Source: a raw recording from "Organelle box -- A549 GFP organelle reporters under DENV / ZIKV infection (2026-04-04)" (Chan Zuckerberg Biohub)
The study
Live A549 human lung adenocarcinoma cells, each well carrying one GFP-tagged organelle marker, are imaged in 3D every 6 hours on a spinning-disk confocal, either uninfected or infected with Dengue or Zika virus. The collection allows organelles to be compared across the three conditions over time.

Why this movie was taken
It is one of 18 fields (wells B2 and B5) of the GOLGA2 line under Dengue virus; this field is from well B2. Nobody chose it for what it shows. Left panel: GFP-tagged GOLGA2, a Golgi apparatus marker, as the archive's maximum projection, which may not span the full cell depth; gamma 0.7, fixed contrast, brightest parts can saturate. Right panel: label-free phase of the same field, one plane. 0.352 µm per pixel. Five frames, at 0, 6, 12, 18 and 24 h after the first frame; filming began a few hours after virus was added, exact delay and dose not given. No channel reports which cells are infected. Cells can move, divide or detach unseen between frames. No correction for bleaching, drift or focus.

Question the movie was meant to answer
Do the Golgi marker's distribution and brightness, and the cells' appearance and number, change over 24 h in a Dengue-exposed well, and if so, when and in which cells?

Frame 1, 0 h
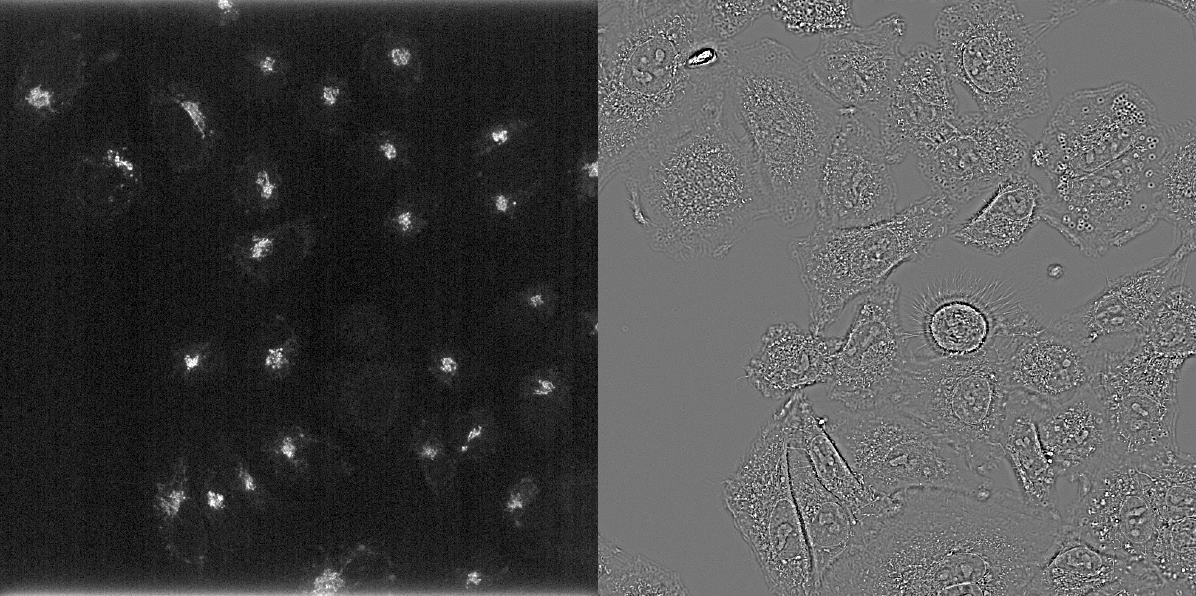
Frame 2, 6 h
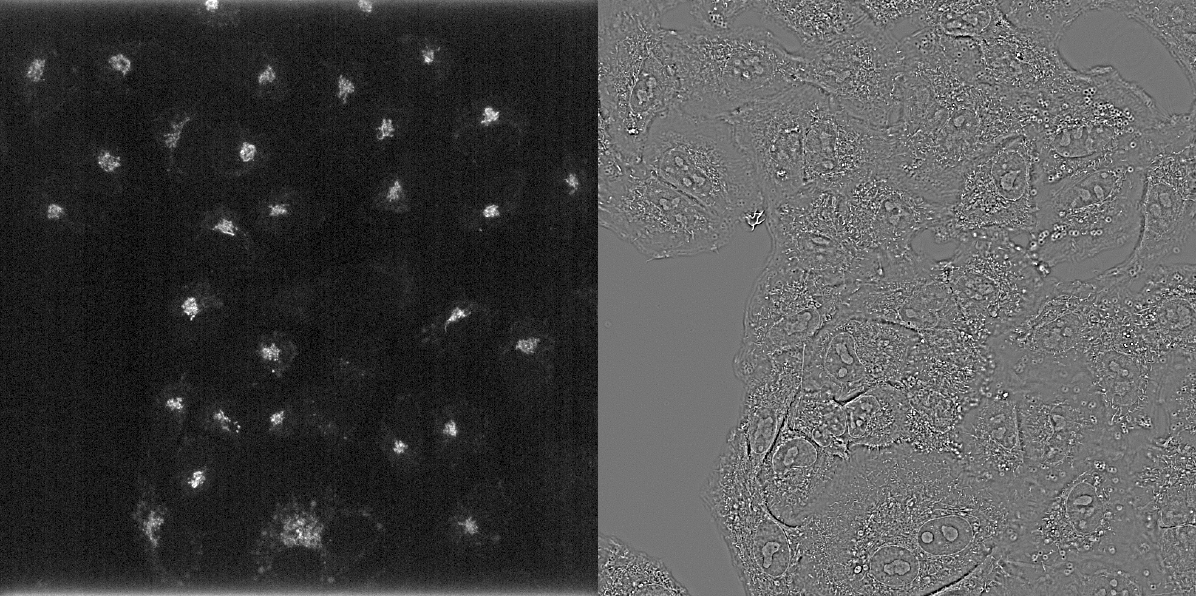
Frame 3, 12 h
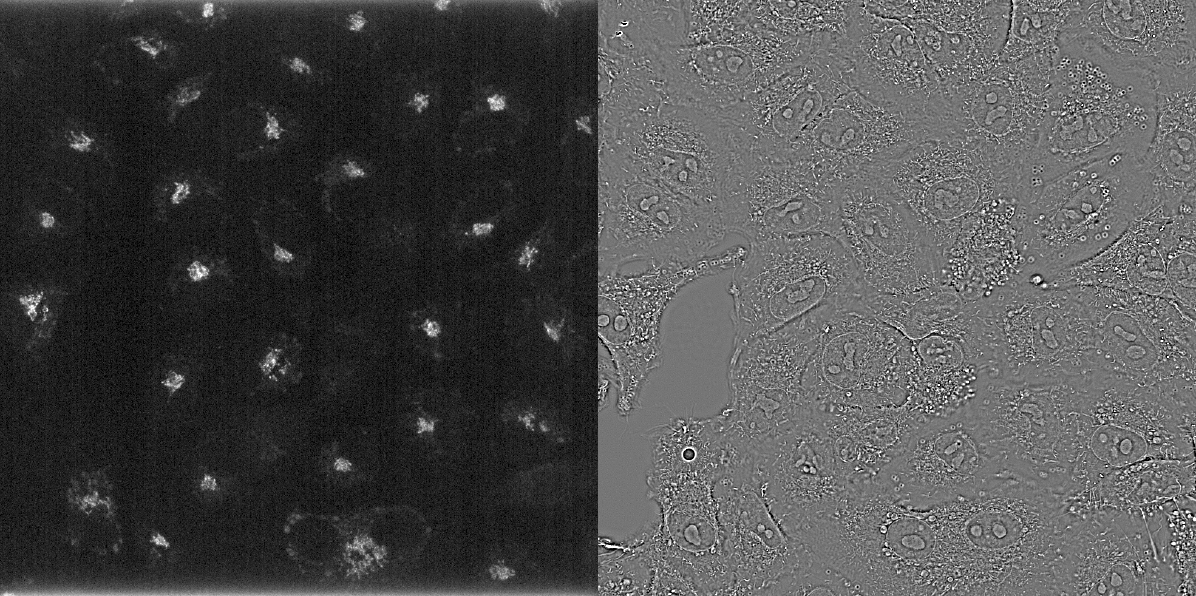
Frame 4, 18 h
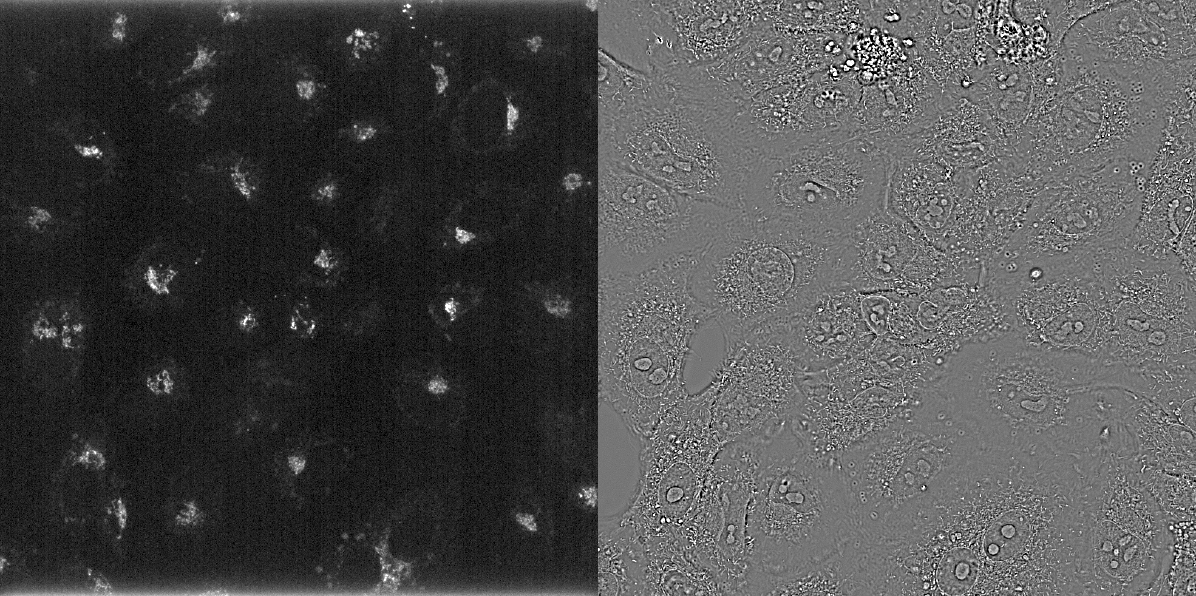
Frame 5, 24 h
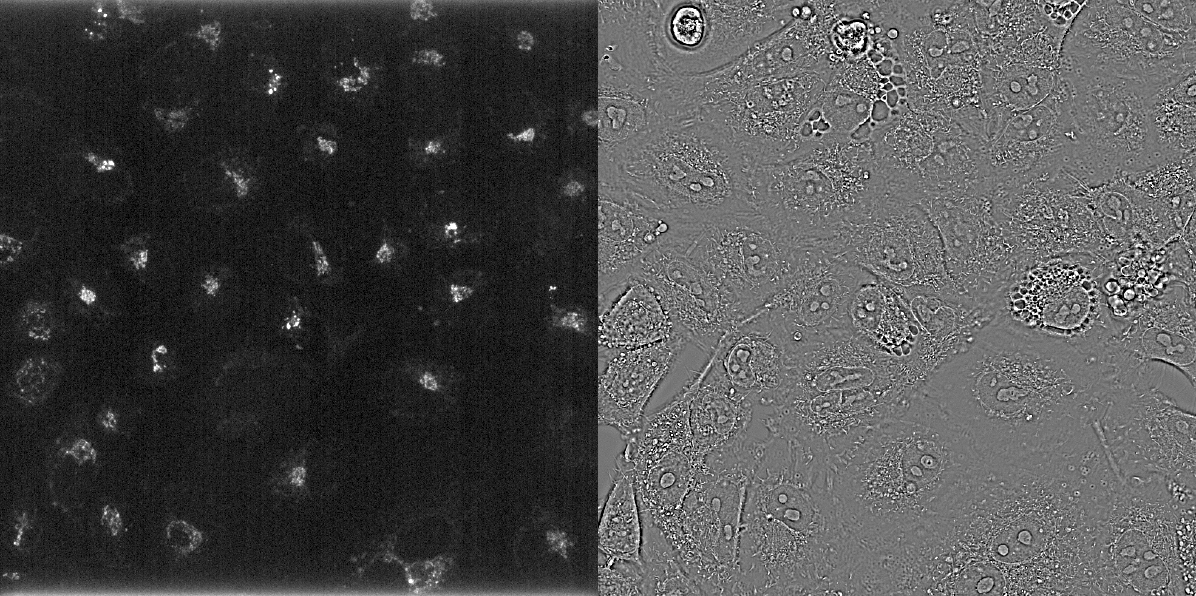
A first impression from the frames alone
Golgi ribbon loosens across many cells from 18 h and stays loose, without scattering from the nucleus. The frames show tight juxtanuclear GOLGA2 clusters giving way to crescents, lacy networks and separated puncta at 18 and 24 h, while most stay beside the nucleus. Earlier counts put irregular clusters at 41-45% late against 10-20% in three uninfected fields, with two other Dengue fields similar. It is established that microtubules and dynein hold stacks near the centrosome, while GRASP/golgin links join them laterally. Loosening with retained position therefore suggests weakened stack linkage or altered ER-to-Golgi input more than microtubule loss. Dengue as the cause is an inference, because infection is not marked per cell.

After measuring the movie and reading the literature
Golgi loosens in dengue-exposed lung cells
After 24 hours of filming, 17 of 32 Golgi measured in this dengue-exposed field were loose rather than tightly clumped, up from 3 of 24 at the start, against 13 of 80 in two uninfected fields; most still lay near the nucleus, and whether the loosened cells were infected could not be seen.

No channel shows which cells are infected and no cell was tracked, so cause and mechanism are inferred. What is seen is a change in Golgi shape.

At the start nearly every Golgi, in every condition, is a tight clump beside the nucleus. In this Dengue-exposed field many become hollow rings, crescents, lacy patches or loose puncta. Loose Golgi rise from 3/24 at 0 h through 8/26 at 12 h and 11/26 at 18 h to 17/32 at 24 h. The rise may begin at 12 h here, rather than 18 h. It repeats in the same well (21/35) and the second Dengue well (18/26). Two uninfected fields end at 5/37 and 8/43; a third, probably uninfected, at 9/31. Partly blind scoring of shuffled crops agrees: 28/42 loose in Dengue and 4/28 in the opened uninfected fields at 24 h, though main alone is only 6/14.

Crowding, dimming and focus do not explain it. The maximum projection could turn a Golgi lying over a nucleus into a ring or clip part of it; controls share it, but cell height was not measured. Fixed-threshold measures hardly change in main.

'Without scattering' is less secure. In main, distant puncta do not rise and the distance to the nucleus is unchanged in the 24 of 32 Golgi I could mark, but the unmarked ones include two spread Golgi. In both other Dengue fields distant puncta do rise. In Zika, one field fragments and dims without enlarging.

Virus exposure is the likely cause. The first reader's mechanism, weakened stack linkage, is not tested by these images; nor is the exclusion of microtubule loss. I favour, as inference, displacement by a viral compartment: in Zika-infected astrocytoma cells at 24 h, GM130 goes from one unit to a more dispersed structure in and around the viral compartment at the centrosome (PMC8699624; PMC13517270). Golgi stress from viral cargo is the main rival: Dengue and Zika disperse GM130 in other cell lines at 48 h (PMC8648732).

No paper accompanies the record. The effect is known in kind; what I did not find in print is its timing in live Dengue-exposed A549 cells and its mostly in-place form. The decisive test is GM130 with NS3, ER and centrosome markers: displacement predicts Golgi lining viral compartments in antigen-positive cells only.

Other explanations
1. Golgi stress or cargo overload, about 25%. For: Dengue, Zika and NS1 alone alter GM130 (PMC8648732); the rise in distant puncta in the other Dengue fields fits early scattering. Against: published pattern is cytoplasm-wide, and most main-movie Golgi remain near the nucleus.
2. Weakened lateral stack linkage (GRASP/golgin), the first reader's preferred mechanism, about 10%. For: compatible with looseness in place. Against: nothing measured is specific to it. The argument against microtubule loss is also untested, since position was measured roughly and with a biased sample.
3. General sickness, interferon or death response including bystanders, about 10%. For: vacuolated and debris-like cells at 18-24 h. Against: many loosened cells look intact in phase.
4. Well-to-well culture difference, about 5%. Two wells per arm agree, but this is not excluded.
5. Imaging artefact, including projection, about 5%. Dimming, focus and crowding fail as explanations. The maximum projection may cut depth or flatten a Golgi lying over the nucleus into a ring; a change in cell height could therefore alter shape. Controls share the projection, but cell height was not measured.
6. Mitotic Golgi, under 2%: most loosened ones sit by interphase nuclei with nucleoli.

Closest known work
Nearest: PMC8648732 (opened): GM130 in Dengue- and Zika-infected Vero, BHK-21 and C6/36 cells at 48 h; expansion/fragmentation through the cytoplasm, plus TFE3 activation; NS1 alone suffices. Same: virus, marker, direction. Differs: fixed, no A549, 48 h only, no quantified Golgi shape in the passages read, scattering rather than mostly retained position.
PMC8699624 (opened in passages): Zika in SNB19 cells at 24 h; GM130 goes from one contiguous unit to a more dispersed structure at the viroplasm core and surface; the Fig. 3g caption indicates this is shown. Same: geometry, time. Differs: Zika, astrocytoma, fixed.
PMC13517270 (opened in passages): repeats that dispersal with Zika and with NS3 alone. Differs: no Dengue in the passages read; SNB-19 cells for these experiments.
PMC8435300 (opened in passages): Golgi barely visible by EM in Zika-infected glioblastoma cells.
PMC10754076 (opened in passages): flavivirus ER concentrated in perinuclear compartments; no Golgi result in the matched passages.
PMC13288479 (opened, no Golgi match): Zika and West Nile aggresomes in A549.
PMC7381349 (opened, no Golgi match).
PMC7925091 (not opened; abstract): hepatitis C fragments the Golgi. PMC11627363 (not opened; abstract): H5 influenza fragments Golgi in A549.
Left as new: live 6-hourly timing in Dengue-exposed A549 cells, and the mostly in-place form.

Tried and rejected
Fixed-threshold solidity and piece counts showed almost no change in main, so the result there depends on scaling to each Golgi's own peak; with that scaling it holds at 20%, 30% and 45% of peak. One robustness run returned no output and was repeated in smaller form. Dimming, defocus and crowding were tested and rejected. Projection effects could not be tested without the stack. A sixth movie could not be opened. Folder other9 was not opened by me; totals are given without it. 'Stays loose' is population-level only, since cells were not tracked. The first reader's 41-45% vs 10-20% was not reproduced with the same scoring; my 24 h values by solidity, 53-69% vs 14-19% (29% in other9), agree in direction.

